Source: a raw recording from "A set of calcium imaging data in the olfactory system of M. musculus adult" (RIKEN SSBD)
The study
The authors use in vivo two-photon GCaMP imaging at several levels of the adult mouse olfactory system, from sensory neurons to mitral/tufted cells, to compare activity during nasal airflow (natural breathing, artificial sniffing or continuous flow) and during odors.

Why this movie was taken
It is one of a series of short scans of the dorsal olfactory bulb in an anesthetized mouse, recording mitral/tufted cell dendrites in glomeruli with GCaMP3. No odor is listed; sniff times and the airflow condition of this file are unknown. Both panels show the same 509 x 56 µm strip (0.66 µm per pixel). Top, gray: fluorescence, fixed contrast, lightly smoothed. Bottom: dF/F against the mean of the whole movie, 5 µm blur: black no change, red +12%, yellow +32%, white +60% or more, blue -10%, cyan -20%. Because the baseline is the movie mean, colors are relative to that average, not to a resting period. There are 120 frames, 0.061 s apart, 0.0 to 7.3 s. Detector offset is not subtracted, and motion and bleaching are not corrected. Individual glomeruli are not labeled.

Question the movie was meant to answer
Does mitral/tufted dendrite fluorescence change over time without a listed odor, and if so, where and with what timing?

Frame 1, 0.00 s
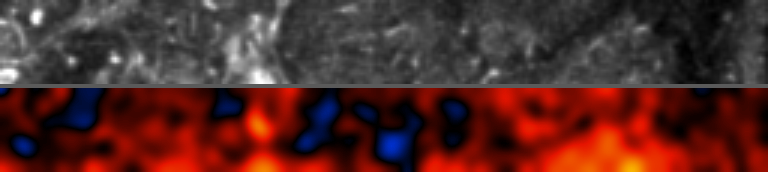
Mitral and tufted cells are the bulb's output neurons, and here their GCaMP3-filled dendrites report calcium entry in the glomerular layer. Each principal cell typically sends one apical tuft into a single glomerulus, where axons of sensory neurons sharing one odorant receptor release glutamate onto it. Periglomerular and short-axon cells shape that drive by inhibition. From other work, many olfactory sensory neurons also respond to the mechanical force of airflow, so sniffing alone can pace glomeruli without odor; the movie asks whether tufts fluctuate here, and whether they do so together or glomerulus by glomerulus. GCaMP3 decays over hundreds of milliseconds, so it smooths spiking and can blur fast sniffs.

The strip cuts through finely textured, rounded neuropil that is probably several glomeruli, with bright processes and possible cell bodies between them; the dark gaps are probably vessels or unlabeled tissue. As recording starts, calcium signal is above its movie average across much of the tissue, most strongly (about 30%) in the neuropil beside the large dark gap, while patches of the central neuropil sit about 10% below. That unevenness suggests the tufts there are already active or recovering from earlier input, but one frame cannot separate this from noise, bleaching or motion.

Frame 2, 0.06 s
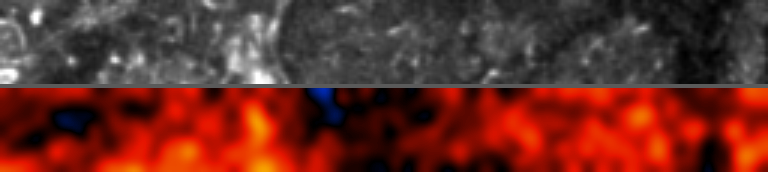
Tuft calcium stays above its movie average across most of the strip, but the territories move in different directions. The rounded neuropil beside the dark gap eases from about 14% to 11% above average, while the neuropil beyond the gap climbs from about 4% to 12% and the process-rich tissue from about 6% to 10%, without an obvious shift. The central neuropil stays close to average and keeps one small low patch near its edge.

Sensory input reaching several glomeruli at slightly different moments of one sniff could produce this, and GCaMP3 can begin to rise this fast. But the change rests on a single 61 ms step in dim tissue, where few photons make dF/F jumpy, so it is not yet a response. The small spot beside the gap that reached about 30% has already faded, so the spot itself was probably noise, although the territory around it remains raised. Three other scans of this series also begin about 3-5% above their own means, so part of the shared elevation is probably bleaching or settling at scan onset rather than input.

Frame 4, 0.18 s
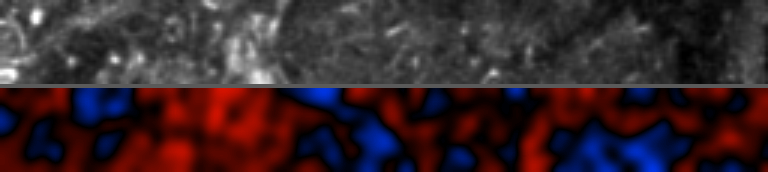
Most of the tufts lose the calcium signal they shared at the start, falling back toward the movie average within roughly 0.12 s. The drop is uneven. The rounded neuropil next to the dark gap goes furthest, from about 11% above average to 3% below it, with patches near 7% low. The bright clump and process-rich tissue bordering the central neuropil fall from about 10-14% to about 5-6% above average, and the central neuropil, barely raised before, only returns to average.

If this is calcium, mitral and tufted dendrites are clearing it after input that ended before or near the start of recording, and glomeruli differ in how far they recover. GCaMP3 releases calcium with a time constant of roughly 0.15-0.19 s when warm (PMC4429559, PMC4630588), so a fall over 0.12 s is brisk but not impossible. Photon noise, slight motion in depth and the onset settling or bleaching shared with other scans probably contribute. No sniff-locked rhythm can be judged yet.

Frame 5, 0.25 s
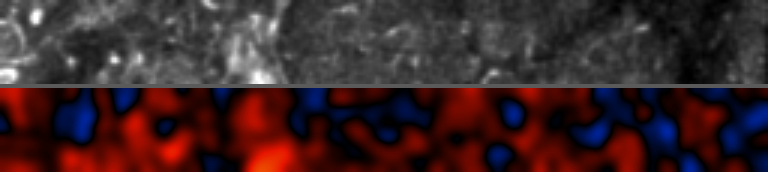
The tufts in the rounded neuropil beside the dark gap turn upward within one 61 ms step, from about 3% below average to about 2% above, while most other tissue changes little or keeps falling. Patches still point both ways, but the territory shifts as a whole, so photon noise alone is an unlikely cause. New calcium entry could reverse the fall this fast, since GCaMP3 brightens with a half-time of a few tens of milliseconds at high calcium (PMC4630588). Slight motion in depth could do the same, and one step cannot decide.

The strongest local gain, to nearly 20% above average, lies at the flank of the bright clump bordering the central neuropil. Calcium entering a local dendrite or cell body could do this. But neighbouring bright tissue falls at the same moment, and a small shift of a sharp bright edge would give the same paired change. Only persistence with a slow decay would favour activity.

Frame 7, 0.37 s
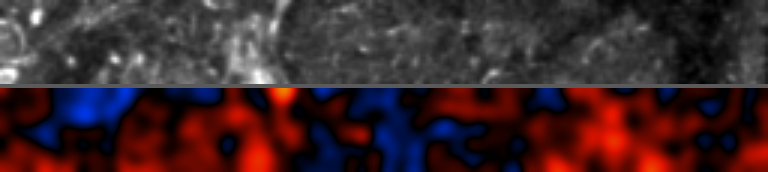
Mitral and tufted tufts in the rounded neuropil beside the dark gap probably take up calcium together here. Their signal climbs over two 61 ms steps from about 2% to 6% and then 8% above average, with patches near 14%, while the neuropil itself brightens slightly without an obvious shift. A fast rise shared across one rounded unit is what glutamate release from a glomerulus's shared sensory axons would produce. A small hot spot within it fades at once, so that part is probably noise.

The central neuropil does not join in; it stays at average, with a few patches about 7% low. This hints at glomerulus-by-glomerulus timing, though lateral inhibition cannot be inferred from so shallow a dip.

The gain flanking the bright clump has persisted, weakening slightly, so brief flicker is less likely, but a sustained small displacement remains possible. Two frames cannot tie any of this to a sniff.

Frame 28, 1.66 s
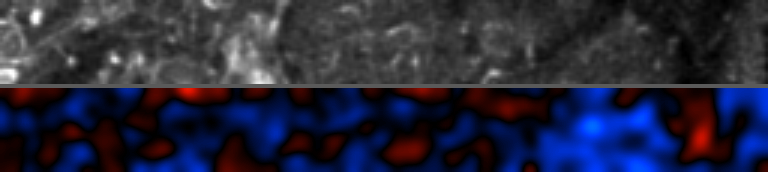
The tufts in the rounded neuropil beside the dark gap are cycling rather than giving a single response. Their signal peaks about 6-8% above average near 0.37, 0.67 and 1.10 s, makes only a weak return near 1.53 s, and dips between these peaks, ending about 7% below average. The intervals of 0.3-0.45 s match the 2-4 Hz breathing of anesthetized rodents (PMC7378796). So the rise at 0.37 s was probably one phase of a breath-paced fluctuation.

Swings shared across the territory argue against photon noise. Sniff-paced glutamate release fits them: mitral/tufted signals carry power at the breathing frequency even before odor, with GCaMP3 too (PMC4429559). Breathing or pulse could also move this dim tissue in depth.

The neuropil beyond the gap cycles at a similar pace, but about 0.1 s later, so the sites do not simply brighten together. The process-rich tissue and bright clump join the later swings weakly while losing their early elevation, from about 6-8% near 1.2 s to around average; fading activity, bleaching or drift could explain that. The central neuropil stays near average without a clear cycle.

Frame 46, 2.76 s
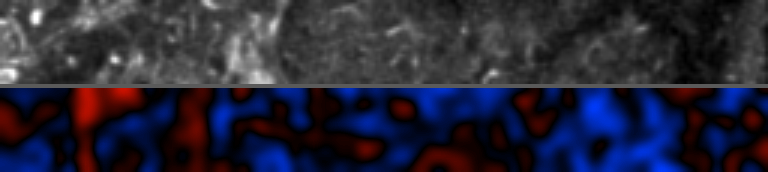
The tufts in the rounded neuropil beside the dark gap run through three more cycles, peaking about 5-7% above average at 1.84, 2.21 and 2.58 s and sinking about 5-7% below it at 2.02 and 2.39 s. By 2.76 s they are about 4% low again. An interval of 0.37 s, steady over three peaks, is what regular breathing under anesthesia would impose on sensory input.

The other territories follow rather than lead. The signal is below average across most of the strip near 2.45 s, when the rounded neuropil is already recovering, and the neuropil beyond the gap peaks about 0.06 s after it. In the process-rich tissue farthest from the gap, an oblique bundle of processes goes from about 10% low at 2.45-2.52 s to 6% high at 2.70 s and still stands out at 2.76 s. The central neuropil drifts from about 4% above to 3% below average but does not cycle, which again suggests that glomeruli differ in how strongly they are driven.

The falls take about 0.18 s, within reach of warm GCaMP3 after brief input. Movement in depth remains possible without a breathing trace.

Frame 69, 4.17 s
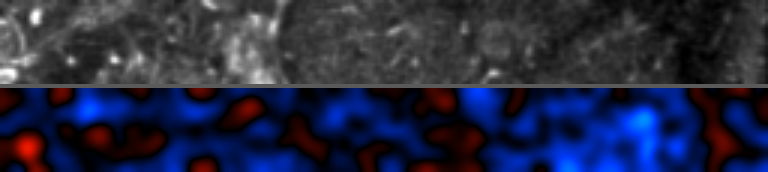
The tufts in the rounded neuropil beside the dark gap keep cycling, with highs near 2.94, 3.31, 3.62 and 3.99 s and no sustained calcium rise. The first three highs average about 5-7% above the movie mean, the last only about 2%, and the lows near 3.83 and 4.17 s deepen to about 7% below. Sniff-driven glutamate release could pace this few-hertz rhythm while the tufts' mean level sinks; slow change in depth could also lower it. The central neuropil hardly takes part, and tissue beyond the gap peaks slightly later.

The oblique bundle raised at 2.70 s sinks to about 8-11% below average from 3.2 to 3.7 s, then returns to near average by 4.0 s. Near its far end, a small spot between a bright ring-like profile and a bright cell body or process behaves separately, staying roughly 10% above average from about 3.7 s to 4.2 s throughout the faster cycles. Neighbouring bright profiles shift sideways by less than 0.1 µm, so a local change in dendritic calcium is more likely there than lateral displacement, though focus cannot be checked.

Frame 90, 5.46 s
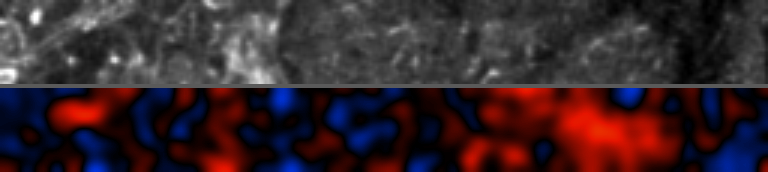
Two sites change independently here. The tufts in the rounded neuropil beside the dark gap reach their deepest low so far at 4.54 s, about 13% below average with patches near 20%, while the central neuropil stays at average. Lows continue to recur near 4.54, 4.91 and 5.28 s, but the highs between them barely exceed average until the signal climbs from 8% below to 7% above it by 5.46 s. The rhythm therefore keeps time while its level and strength vary, as weaker breath-driven input would allow; movement in depth could also change its strength.

An oblique bundle of processes in the process-rich tissue farthest from the gap probably carries a genuine local calcium transient, the most convincing so far. About 8% low at 4.23 s, it rises to about 16% above average at 5.09-5.21 s, with roughly 24% at its brightest part, and eases to about 6% by 5.46 s. That decline is slow enough for GCaMP3. The bundle brightens along its length, nearby profiles shift sideways by less than 0.1 µm, and no opposite-signed flank appears, so lateral movement explains it poorly. Synaptic input or spikes in a few dendrites could produce it, but its cell type is unresolved.

The small spot near the ring-like profile has faded.

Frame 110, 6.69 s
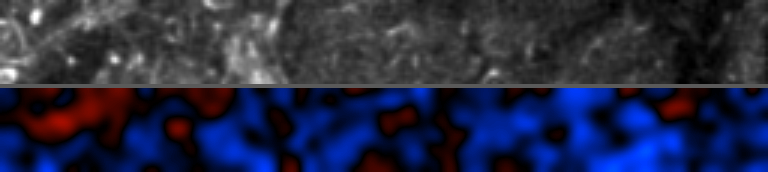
The oblique bundle of processes in the far process-rich tissue brightens a second time, and this now looks like local dendritic calcium more than movement. From about 6% above average at 5.46 s it climbs back to 15% at 5.64 s, some 0.4 s after its earlier peak and so roughly one breath later. It then declines over about 0.35 s to average by 6.01 s, a pace GCaMP3 can follow. Sideways movement nearby stays below 0.1 µm, although a change in focus cannot be excluded. Afterwards it only fluctuates within about 4% of average.

The tufts in the rounded neuropil beside the dark gap gain no lasting calcium signal and continue the same swing, with highs about 4-6% above average near 5.83, 6.16 and 6.50 s and lows about 6% below it near 5.64, 6.01, 6.32 and 6.69 s. Returns of about 0.35 s fit few-hertz breathing.

Tissue on both sides of the rounded neuropil follows it by roughly 0.1 s. Staggered sniff input to different glomeruli could cause this; a single tilt travelling along the strip would not readily delay both sides equally. Much of the strip now spends more time below average, probably partly from bleaching.

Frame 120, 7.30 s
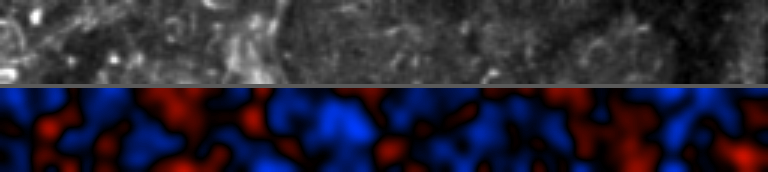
The tufts in the rounded neuropil beside the dark gap go through two more swings and finish without a sustained calcium response. Their signal averages about 7% above the movie mean at 6.93 s, 3% below it at 7.05-7.12 s, 6% above at 7.24 s and 1% above at 7.30 s. Across the recording its highs recur about every 0.36 s, or 2.8 Hz, which suits anesthetized breathing.

The rest of the strip is mostly low at 7.18 s, when this neuropil is already recovering, and regains scattered patches by 7.30 s. The neuropil beyond the gap and the tissue toward the bright clump both lag, so neighbouring territories hold different phases of one rhythm. The oblique bundle, a few percent high until 6.99 s, joins the shared drop by 7.12 s, so it carries a weak breath-paced component besides its slower transient.

The strong swing fills a rounded, glomerulus-sized territory, while the central neuropil moves by less than 1%, and sideways motion at this rhythm is under 0.1 µm. Sniff-paced glutamate release onto mitral/tufted dendrites is therefore the likelier cause. Movement in depth is not excluded, because no breathing trace or calcium-insensitive label was recorded.

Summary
Mitral and tufted cells receive glutamate from sensory axons in glomeruli, and their GCaMP3-filled tufts report the resulting calcium. Airflow alone can drive some sensory neurons, so sniffing could pace these tufts. Much of the strip started above its movie average (0.00 s) and lost most of that by 0.18-0.25 s; three other scans of the series also start high, so bleaching or onset settling probably contributes. The rounded neuropil beside the dark gap, probably a glomerulus, then cycled throughout, with highs about every 0.36 s (2.8 Hz). It usually swung about 5-7% either side of its average, with its deepest low, 13%, at 4.54 s. The central neuropil carried less than 1% at this rhythm. Neuropil beyond the gap and process-rich tissue kept the same rhythm about 0.08 s later. An oblique bundle far from the gap was low from about 3.0 to 3.9 s, then raised from about 5.0 to 5.85 s. No territory held a lasting rise. GCaMP3 decays with a time constant near 0.15-0.19 s when warm (PMC4429559, PMC4630588), so these swings are within its reach.

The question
Yes for fluorescence, probably for tuft calcium. Fluorescence changes without a listed odor, regularly and most strongly in the rounded neuropil beside the gap, weakly or not at all in the central neuropil, and about a quarter cycle later elsewhere. The rate fits anesthetized breathing at 2-4 Hz (PMC7378796). The swing follows the outline of a rounded, glomerulus-sized unit, and three other fields of the series show the same 2.8-2.9 Hz, one of them almost entirely in a single rounded patch. Sideways movement at this rhythm is only about 0.05 µm, far too small to cause it. This favours sniff-paced glomerular activity. The movie does not prove it, because it has no breathing trace, no marked airflow and no measure of movement in depth. Percentages are probably underestimates, since the detector offset was not subtracted.

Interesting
1. The oblique bundle stays raised from about 5.0 to 5.85 s, dips near 5.4 s and peaks again near 5.65 s, about one breath after its first peak, then fades over about 0.35 s. It brightens along its length without a dark flank or lateral shift, so local dendritic calcium, partly paced by breathing, is a good guess. Confidence is moderate; its earlier trough could still reflect focus. A calcium-insensitive second fluorophore and z-stack registration would test this.

2. The rounded neuropil swings at least ten times more than the central neuropil. Its glomerulus may receive more airflow-sensitive input, or its tissue may move more in depth. Confidence is high for the difference, moderate for activity as the cause. In other work, blocking spikes with TTX cut most breathing-frequency voltage signal in the bulb even before odor (PMC4429559). Recording breathing while switching between natural breathing, artificial sniffing and continuous flow, with glomeruli mapped by odor, would separate these here.

3. Tissue on both sides of the rounded neuropil lags it by about 0.08 s, in both halves of the recording. Glomeruli driven at different phases of the sniff would do this; a tilt sweeping along the strip would more naturally delay one side and advance the other. Confidence is high for the lag, moderate for glomerular timing. Faster scanning with a breathing trace, and blocking glutamate receptors, which should spare movement, would help decide.

